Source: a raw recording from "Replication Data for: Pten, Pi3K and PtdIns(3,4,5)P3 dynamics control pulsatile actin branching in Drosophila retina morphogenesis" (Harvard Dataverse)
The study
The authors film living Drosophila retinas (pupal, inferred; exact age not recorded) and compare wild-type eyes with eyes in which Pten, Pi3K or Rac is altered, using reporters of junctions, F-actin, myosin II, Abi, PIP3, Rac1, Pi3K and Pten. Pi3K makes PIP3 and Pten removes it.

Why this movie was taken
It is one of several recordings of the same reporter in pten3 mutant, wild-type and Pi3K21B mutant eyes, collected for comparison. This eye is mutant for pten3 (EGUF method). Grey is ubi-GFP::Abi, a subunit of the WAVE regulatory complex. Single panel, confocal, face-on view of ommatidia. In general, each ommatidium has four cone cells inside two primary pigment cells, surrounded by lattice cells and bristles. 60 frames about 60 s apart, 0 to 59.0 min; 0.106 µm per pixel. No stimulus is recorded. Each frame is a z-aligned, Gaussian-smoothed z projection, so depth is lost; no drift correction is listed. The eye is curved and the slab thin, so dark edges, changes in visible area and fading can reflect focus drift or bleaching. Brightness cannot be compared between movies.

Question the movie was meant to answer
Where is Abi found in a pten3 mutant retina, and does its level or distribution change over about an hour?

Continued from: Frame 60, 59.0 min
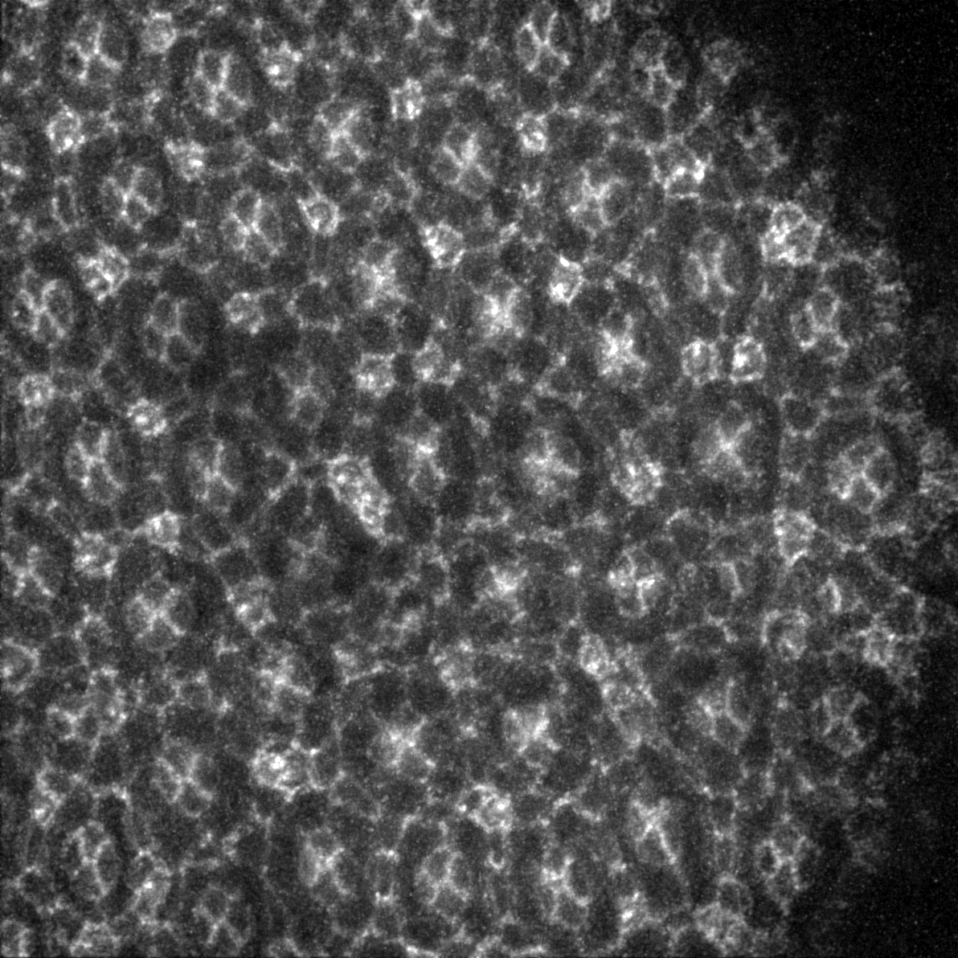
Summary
The pupal eye builds its lattice from cone, pigment, lattice and bristle cells, whose contacts depend on actin and myosin. Abi belongs to the WAVE complex, which Rac activates to drive branched actin assembly; PIP3 can promote this, and losing Pten should raise PIP3. Throughout 0-59 min, the pten3 eye keeps Abi concentrated where cone cells meet and in compact, probably bristle-group, cells, with thinner, patchy Abi along lattice borders.

Compact clusters are the steady part: rings keep their rims and a bright inner spot for the hour, even when single frames look ragged. One contact near the eye's edge gains Abi from about 18 min, holds it to about 43 min, then slowly declines. A box-like group narrows and becomes a ring by 33-36 min. Weak lattice borders change more: one is traced by Abi at 15-16, 20-22, 29-33, 41, 45-47 and 50-51 min and fades between. Local WAVE recruitment and release probably contribute, although depth changes could produce part of this. I saw no clear neighbour exchange.

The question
The movie answers this partly. The location is clear: Abi is enriched at cone-cell contacts and in compact interommatidial clusters, and weaker and uneven at lattice borders. Its level changes little: whole-field brightness stays within about 4%, and bright sites end about 8% dimmer, which bleaching or focus could explain. Local Abi does fluctuate for longer than frame noise: its correlation is about 0.55 after 1 min, 0.3 after 3 min and near zero by 9 min, with no common period across the field. A wild-type eye with the same reporter has Abi in the same places and fluctuations that fade equally fast. That is one eye of unknown age, so a difference in level, pulse size or individual contacts is not excluded, and PIP3's role is untested.

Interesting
First, one lattice border gains and loses Abi at least six times at uneven intervals of about 5-10 min. Lattice cells are known to pulse actomyosin (PMC12848579), so this may be repeated WAVE recruitment as the contact lengthens and shrinks. I am fairly sure of the recurrence, less of its cause. Imaging Abi with a membrane marker in full z-stacks every few seconds would separate recruitment from tilt.

Second, an elongated cluster keeps a nearly constant Abi level for the whole hour beside an ommatidium that stays dim. The persistence is clear; the dimness may be depth or lost light, since another dim ommatidium keeps a clear cone cross. Cell-type markers and photobleaching recovery would identify the cells and test whether retained Abi turns over slowly.

Third, several lattice cells lie between some ommatidia and the compact clusters are unevenly spaced. A second pten3 eye looks similarly irregular, while a wild-type eye looks regular, so the mutation is a likely cause, but young age or incomplete cell removal could also explain it. Counting cells and contacts in age-matched wild-type and pten3 eyes, followed for longer, would test it.

